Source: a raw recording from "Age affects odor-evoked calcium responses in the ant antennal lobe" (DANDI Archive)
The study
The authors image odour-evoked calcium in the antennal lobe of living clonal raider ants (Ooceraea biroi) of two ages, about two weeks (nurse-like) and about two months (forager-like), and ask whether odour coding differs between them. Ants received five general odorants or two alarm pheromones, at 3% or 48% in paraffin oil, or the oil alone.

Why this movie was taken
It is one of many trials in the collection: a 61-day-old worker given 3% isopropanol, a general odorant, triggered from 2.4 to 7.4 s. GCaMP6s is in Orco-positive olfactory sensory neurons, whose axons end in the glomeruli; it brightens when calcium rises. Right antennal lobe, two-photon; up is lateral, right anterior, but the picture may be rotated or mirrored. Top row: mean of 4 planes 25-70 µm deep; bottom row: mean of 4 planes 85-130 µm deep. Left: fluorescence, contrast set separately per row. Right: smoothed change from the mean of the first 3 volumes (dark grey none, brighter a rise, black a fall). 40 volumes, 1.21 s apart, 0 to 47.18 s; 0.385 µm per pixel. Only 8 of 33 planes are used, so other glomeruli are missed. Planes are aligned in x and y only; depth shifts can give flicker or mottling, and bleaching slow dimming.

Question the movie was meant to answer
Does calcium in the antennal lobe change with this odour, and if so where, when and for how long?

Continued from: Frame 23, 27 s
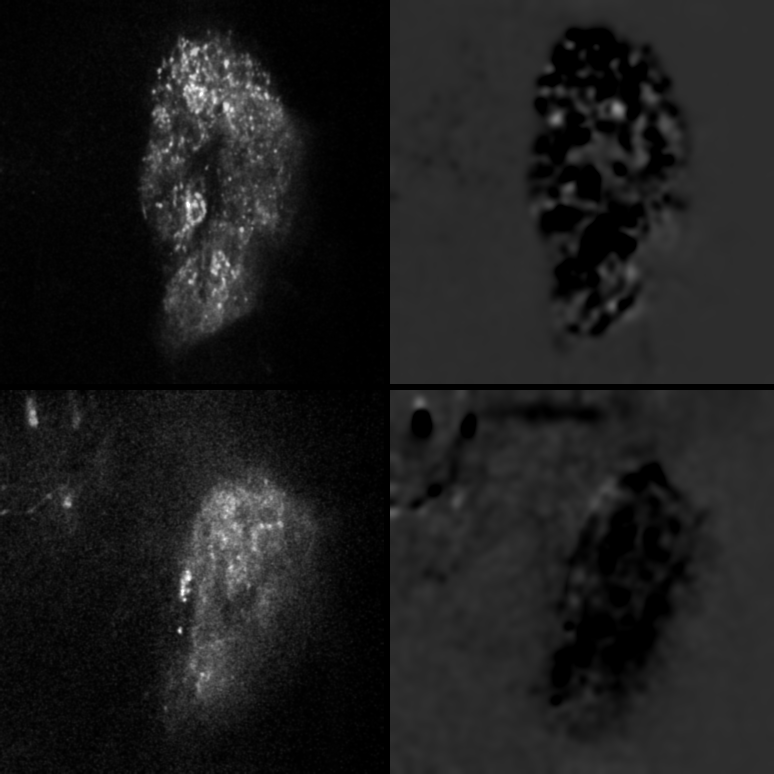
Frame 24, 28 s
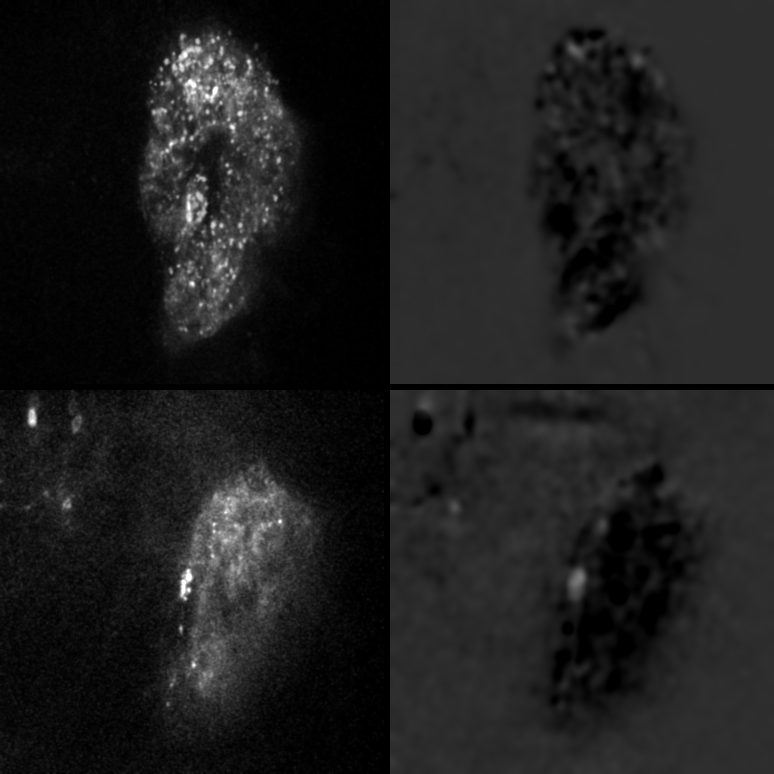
The shallower antennal lobe returns most of the way to its resting position within one volume, which again shows that the sensory axons at 27 s were displaced rather than drained of calcium. Their puncta reappear across the neuropil, and the ring beside the core gives way to the compact bright cluster, as at 24 s. The broad falls shrink to weak mottling, except in the tip and near the narrowing.

The deeper lobe recovers less. Its edge puncta brighten above baseline, but the interior stays low and both outside bodies remain reduced, so the tissue has probably kept a depth offset or tilt. This time the deep planes do not lead the recovery; the movement may have fallen between volumes or early in this one, so the shallow-first scan order remains only an inference.

The small rises near the broad end at 27 s do not persist as the shallower tissue returns, so displacement explains them. Only faint spots remain, none a convincing glomerular response about 21 s after the trigger closed.

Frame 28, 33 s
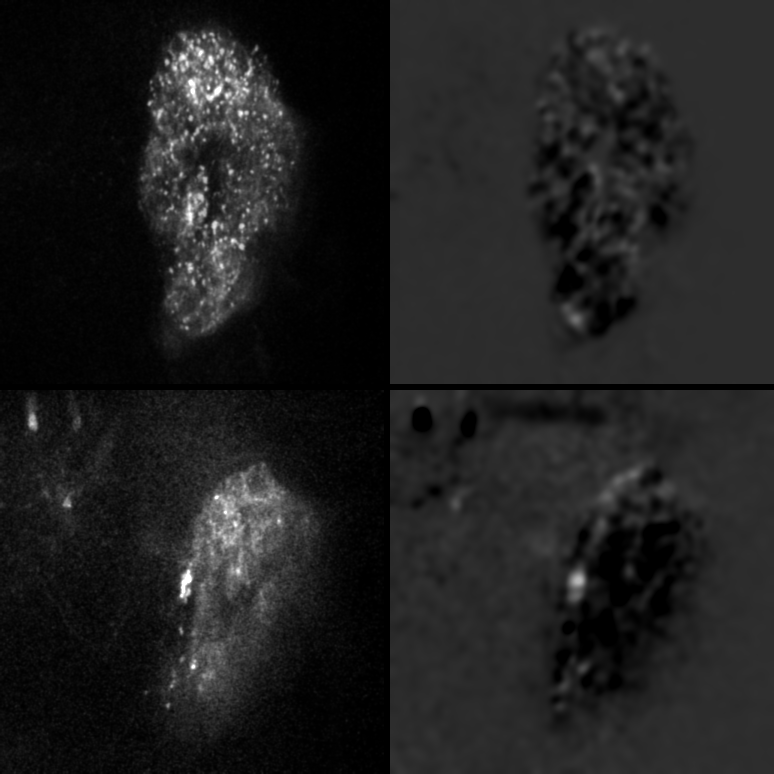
The antennal lobe does not settle at its resting position but drifts through smaller excursions, and its sensory terminals show no new glomerular response. At 29-30 s the band outside the deep lobe nearly recovers and the smaller body partly does. From 31 s both dim again, and by 33 s the two bodies look drawn out into streaks, as tissue moving in depth or during scanning would. The larger body stays dark throughout, so a lasting offset underlies these swings.

The deep lobe's edge puncta and broad-end border are raised while its interior stays low. Bleaching alone would not brighten the border, so displacement or tilt remains likelier, with some bleaching possible underneath.

A small rise at the shallower tip's end persists from 29 s and strengthens by 33 s. It lies beside a strong fall, resembles the one at 16-18 s, and comes over 20 s after the trigger closed, so displaced puncta are likelier than isopropanol-driven calcium.

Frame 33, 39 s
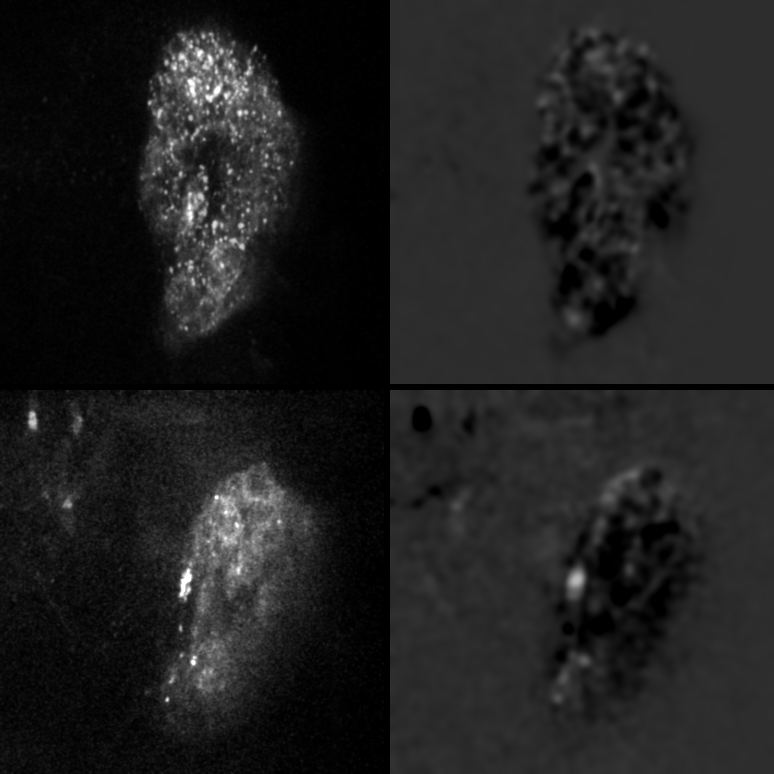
The antennal lobe keeps swinging around an offset position, and its sensory terminals show no late glomerular response about 32 s after the trigger closed. The band outside the deep lobe recovers by 34-35 s, dims at 36 s, then returns close to baseline by 39 s. The smaller body beside it partly follows, while the larger one stays dark. These reversals outside the neuropil again point to moving tissue. The deep edge puncta stay raised and the interior low throughout, so a lasting displacement or tilt persists beneath the swings, perhaps with some bleaching.

At 39 s a rise appears at the deep lobe's narrow end, near the weak candidate of 7 s. Puncta there have moved about 1 µm toward the broad end while the main edge cluster has hardly moved, which suggests local deformation rather than renewed calcium entry. The rise at the shallower tip's end weakens but persists beside its deep fall, still best explained by displaced puncta.

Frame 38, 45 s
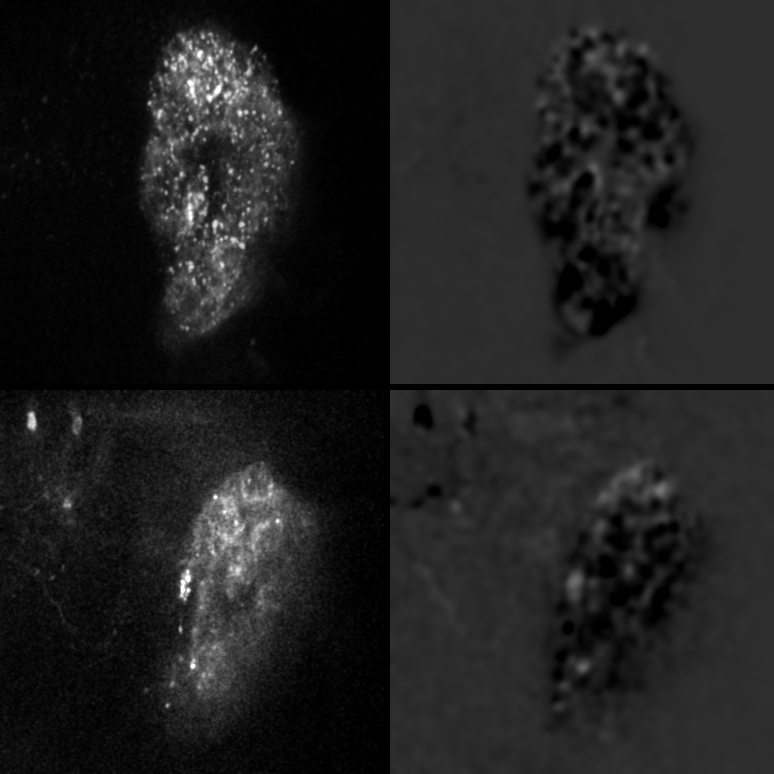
The antennal lobe stays in its offset position with smaller movements, and its sensory terminals show no convincing late response some 38 s after the trigger closed. The deep lobe's narrow end comes closest: its rise shrinks to a spot at 40 s, spreads into a diffuse patch with bright puncta at 42 s, then collapses again by 45 s. A rounded patch like this could be spontaneous calcium in one glomerulus, but its flickering and the shifting puncta nearby favour local movement. Its late return also weakens the 7 s candidate at the same end, since similar rises arise there long after the odour.

Other tissue is still moving through the planes. A fine process well outside the lobe is clearer by 45 s, while the larger body stays dark. The deep edge puncta remain raised but vary in strength, and the broad-end border brightens again. At the shallower tip, the end rise has faded to a faint trace beside its lasting fall, so it was not sustained terminal activity.

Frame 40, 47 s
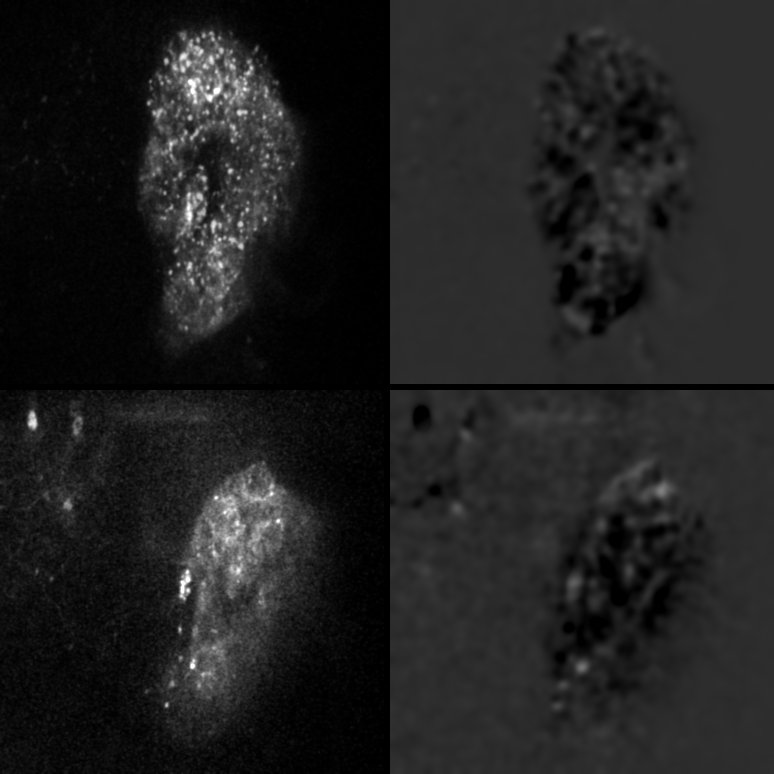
The recording ends with the antennal lobe still moving around its offset position and no late isopropanol response in its sensory terminals. The shallower falls deepen beside the core and through the tip at 46 s, with thin bright edges alongside, then ease by 47 s, when a diffuse weak rise spreads between core and narrowing. That swing, some 40 s after the trigger closed, fits displacement. Outside the deep lobe, the fine process fades again and the larger body stays dark, while the broad-end border stays raised and the edge puncta weaken. The crescent at the shallower tip's end is visible again, so it had not faded for good at 45 s.

Over the whole trial, the flank patch is the best evidence for an odour response: it rose abruptly to about 20% at 6 s, during the trigger, kept its resting pattern, held near 10% to 13 s through several movements and was gone by 18 s. Faint processes beyond the lobe brightened at the same time. A weak response is probable; the oil control is needed to separate odour from airflow, and unsampled glomeruli may also have responded.

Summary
Olfactory sensory neurons carry odour signals from the antenna into antennal lobe glomeruli, where spikes admit calcium and their terminals contact projection neurons and local interneurons. GCaMP6s reports calcium on this input side. At 0 s resting axons outlined the lobe as bright puncta around a dim core. From 4 s, after the isopropanol trigger at 2.4 s, small rises and falls appeared together, also in structures outside the neuropil, so tissue movement already mixed with any calcium signal. A patch about 15 µm across on the shallower lobe's flank rose abruptly to about 20% at 6 s, held near 10% from 8 to 13 s through several movements and was lost by 18 s. Faint processes beyond the lobe brightened by about a third at 6-7 s and returned to baseline by 13-15 s. The lobe made large depth excursions at 22-23 s and 27 s: shallow puncta vanished, a ring appeared, and both changes reversed within one or two volumes, so the axons had been displaced rather than emptied of calcium. Afterwards the lobe moved around an offset position to 47 s, its deep interior staying low.

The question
Probably yes, weakly and in one place. The flank patch rose during the 3% isopropanol trigger, by 6 s, and outlasted it by about 10 s. It was the largest rise in the shallower lobe over 6-10 s, its puncta kept their resting pattern while brightening, and it did not follow the swings of the bodies and band outside the lobe. A patch at nearly the same site rose at the same time, by about 17%, in a second isopropanol trial of this ant. No strong, widespread glomerular response appeared. The deep narrow-end rise at 6-7 s is unconvincing, since similar rises recurred with shifting puncta at 39-44 s, and the 18, 28 and 47 s frames show mostly falls and motion-like edges. Airflow was not controlled here, and other glomeruli were not sampled; the oil control is needed.

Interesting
1. Faint, thin processes beyond the lobe brightened with the patch but cleared sooner, although sensory axons should end in glomeruli. Similar tissue brightened in three other 3% isopropanol trials, one from this ant, and later after propionic acid in this ant, but not in another ant given 48% 4-methyl-3-heptanol. They could be central neurons with unexpected expression, driven by odour or by movement; I cannot tell which. Oil trials, filming the ant and staining for GCaMP and Orco would help. The two compact bodies outside the deep lobe may be related, or autofluorescent.

2. A ring replaces the bright cluster beside the core during both large excursions. It could be a glomerulus rimmed by sensory axons, as in hornets (PMC5469875), or a tract in section. Its recurrence is clear, its identity uncertain. A resting z-stack with synaptic counterstain would tell.

3. The two large excursions came about 5 s apart and reversed quickly, as muscle contraction, gut movement or haemolymph pumping might cause. Movement is very likely, its source a guess, and an odour trigger is doubtful because they began nearly 15 s after offset. Filming the ant during imaging, and comparing their timing across odour and oil trials, would test this.

